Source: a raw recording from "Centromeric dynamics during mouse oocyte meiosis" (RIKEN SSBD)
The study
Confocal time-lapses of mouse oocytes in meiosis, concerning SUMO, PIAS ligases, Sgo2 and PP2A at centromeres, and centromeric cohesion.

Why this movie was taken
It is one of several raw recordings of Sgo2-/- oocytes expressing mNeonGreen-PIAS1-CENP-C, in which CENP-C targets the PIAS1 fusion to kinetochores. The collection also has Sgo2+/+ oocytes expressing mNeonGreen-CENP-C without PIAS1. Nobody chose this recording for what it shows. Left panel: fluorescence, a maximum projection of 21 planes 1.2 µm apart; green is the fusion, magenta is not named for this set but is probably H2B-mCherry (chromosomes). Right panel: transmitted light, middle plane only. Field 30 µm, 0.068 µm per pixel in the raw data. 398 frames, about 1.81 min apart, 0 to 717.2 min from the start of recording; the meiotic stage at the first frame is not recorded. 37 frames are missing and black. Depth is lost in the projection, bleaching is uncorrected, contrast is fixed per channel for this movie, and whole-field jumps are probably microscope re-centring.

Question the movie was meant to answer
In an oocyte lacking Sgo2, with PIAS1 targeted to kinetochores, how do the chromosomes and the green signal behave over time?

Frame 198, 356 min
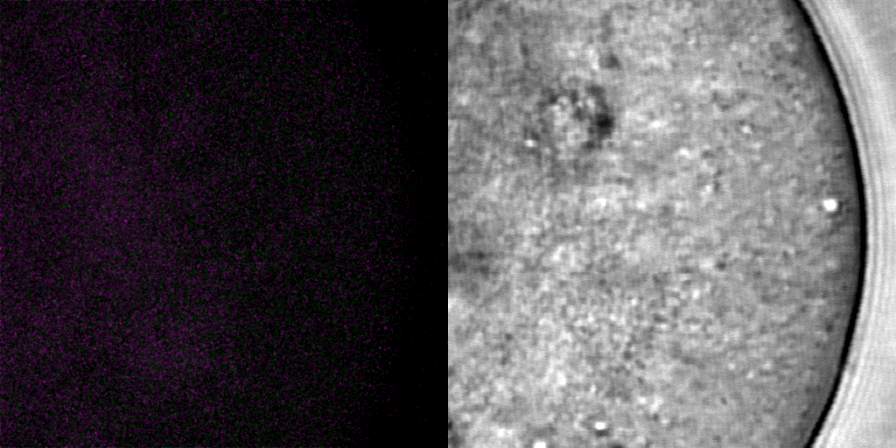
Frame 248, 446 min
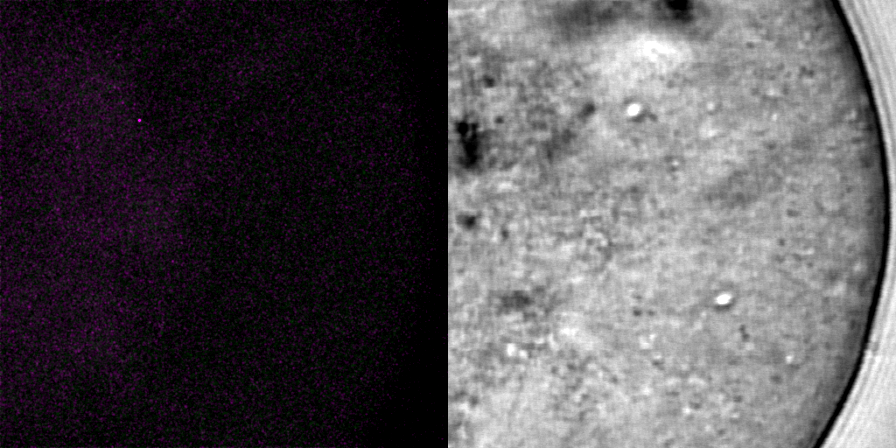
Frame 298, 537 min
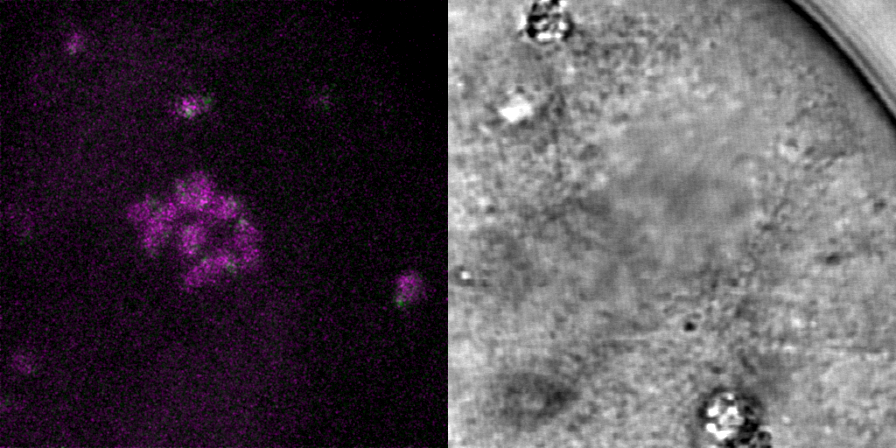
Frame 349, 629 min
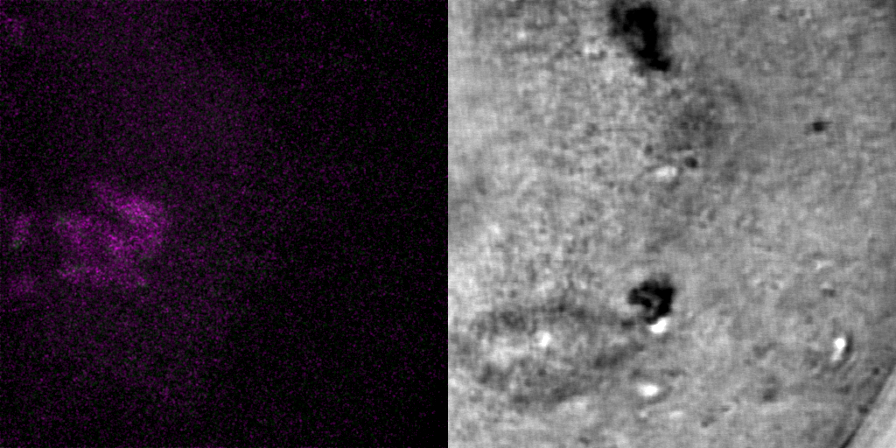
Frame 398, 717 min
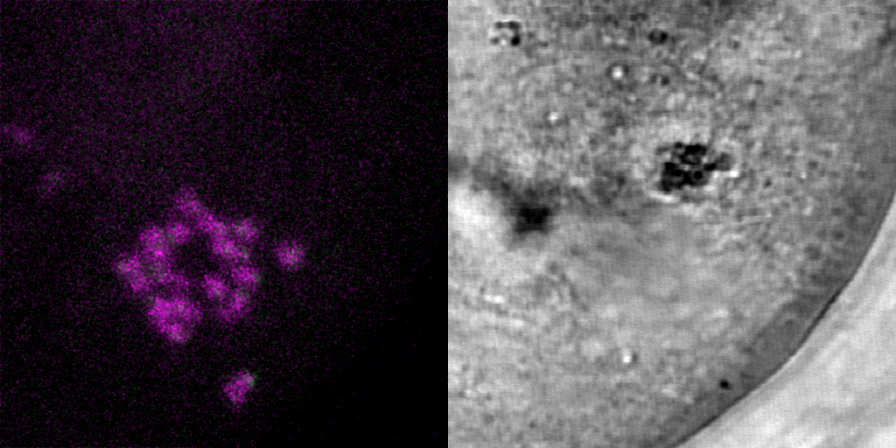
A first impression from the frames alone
Most chromosomes still gather into a ring or thin plate in meiosis II, although sister cohesion is expected to be lost. Frames: the returning chromosomes form an open ring at 522-531 min, a bar about 3 µm wide at 553 min and a ring again at 717 min, with only a minority stranded outside. Knowledge: without Sgo2, centromeric Rec8 is lost at anaphase I onset, so lone chromatids should be unable to biorient. Inference: an ordered plate needs an explanation. Some dyads may stay joined by residual cohesin or DNA linkage, possibly helped by targeted PIAS1. Alternatively, single chromatids may attach merotelically or be held near the equator by arm-directed forces. The mixture of ordered and stray chromosomes is more informative than the scatter alone.

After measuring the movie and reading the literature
Loose chromosomes half-gather into a late plate
In 2 of 4 recordings of mouse eggs lacking the cohesion protector Sgo2, about half of the visible chromosome material gathered hours after the first division into a plate while the rest stayed scattered; whether the gathered pieces were single chromatids or still-paired sisters could not be tested.

The decisive tests cannot be run here: there are no spreads, spindle label or z information, and no Sgo2-/- oocyte without PIAS1. So whether the plate is made of single chromatids or of pairs is open.

Sgo2 protects the last link between sister chromatids at the first meiotic division. Without it, sisters are reported to fall apart in anaphase I and to lack tension-bearing attachments in metaphase II. The first reader saw most chromosomes still gather into a ring or plate.

The plate is real in 2 of 4 such oocytes. In main, the group narrows from 6.7 to 2.6-3.4 µm over frames 298-310 while its length stays 8.3-8.9 µm (images). That is a disc turning edge-on. Chance projection would not give it easily. L7 forms a similar group at frames 355-398. L1 stays scattered, and L8 cannot be scored. Two Sgo2+/+ oocytes keep most chromosomes together.

'Only a minority outside' is not supported at the bar stage. The plate holds 51-62% of visible chromatin in main and 49-61% in L7, and more may be off-screen. The main group was out of view for long periods, so its assembly and any true delay were not seen. The bar existed about 330 min after anaphase I, against about 140-190 min for one control with another construct.

L7 is the only oocyte where bodies can be typed fairly well. Mouse chromosomes are telocentric, so a rod with one end spot should be a single chromatid (established knowledge). One-focus measurements were 171/274 before the plate and 107/133 among later strays, against 6/28 and 19/44 in controls. These repeat the same bodies over frames and concern bodies outside the plate. L8 gave 85/168; L1 and main gave few (26/225, 32/189, 11/51), partly because noise peaks are counted. Body area is half that of controls, but bivalents are smaller too, so size does not decide. Kinetochore rows were not resolved in any bar, control included.

I favour a spindle gathering part of a population of mainly single chromatids (inference, about 0.55). Residual pairs in the plate remain possible (about 0.25). Merotelic attachment, arm forces and a PIAS1 effect are all untested.

The likely source, Ding et al. 2018, could not be opened (citation). The nearest paper opened, PMC5612927, predicts disorder in meiosis II; premature separation with incomplete alignment is known in aged mouse eggs. What is left is a live view of partial order in two oocytes: an extension, not a new phenomenon.

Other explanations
1. Residual dyads (cohesin or DNA linkage) form the plate and singles form the scatter (about 0.25). For: the one-focus bodies counted are strays or pre-plate, so plate members could be pairs; 38% of L7 pre-plate measurements and most in main show two or more foci; size does not exclude it. Against: Sgol2-null oocytes are reported to lack sister cohesion totally at meiosis II.
2. Targeted PIAS1 preserves some cohesion (about 0.07, inside rival 1). For: SUMO and PIAS are reported as required for cohesion maintenance after anaphase I (Ding 2018, as cited in PMC12436617). Against: same fusion, no plate in L1 and wide scatter in L7. No control without PIAS1.
3. Passive clustering or a belt around an uninvaded spindle (about 0.12). For: open centre at frames 294-296 and 388-398; kinetochore foci show no opposed rows across the bar in main or L7, although the control bar gave none either. Against: thickness of 2.6-3.4 µm held over frames 305-310.
4. Chance projection (about 0.03). Against: steady narrowing at constant length.
Remainder about 0.05: a mixture or something not considered.

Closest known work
Nearest opened: PMC5612927 (passages). States that without Sgo2 sisters fall apart in anaphase I, no tension-bearing attachments can form in metaphase II and sisters segregate at random. Same starting state. Left as possibly new: live views of a partial plate in 2 of 4 such oocytes, carrying a PIAS1 fusion.
PMC3816256 (passages): Sgol2-null oocytes, single chromatids on spreads, second division 'completely defective'. Meiosis I imaging; no meiosis II plate described in the passages read.
PMC8629431 (passages): live eGFP-CENPC imaging, single chromatids after meiosis I by other routes; their later alignment not described in the passages read.
PMC5454377 (passages): aged mouse MII eggs with premature sister separation, 45% with misaligned chromosomes against 15%; partial loss, fixed cells.
PMC5347135 (passages): human MII eggs with one to nine single chromatids, merotelic attachment discussed; fixed.
PMC12436617 (passages): single sisters when separase stays active; cites Ding 2018.
PMC8013787 (passages): deprotection in meiosis II; alignment of single chromatids not found in the passages read.

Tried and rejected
Foci per body in main and L1: green too weak or diffuse, many noise peaks. Body size as a chromatid/dyad test: absolute areas half of control, but Sgo2-/- bivalents are smaller too; L8 bivalents gave only 6 isolated peaks, so no ratio was used. Kinetochore position across the plate: no opposed rows in main or L7, but none in the control bar, so that negative does not count. Largest-cluster share in L1: dominated by the polar-body mass. Linking splits main groups in frames 294, 296, 302, 316, 393, 396 (share 0.22-0.58), so shares there were not used. Delay against control: one control, another construct and session, assembly off-screen. Projection: a maximum projection can merge or hide bodies and makes dyads and overlapping singles alike, so it limits all counts and shares; it cannot easily give the conserved-length narrowing.

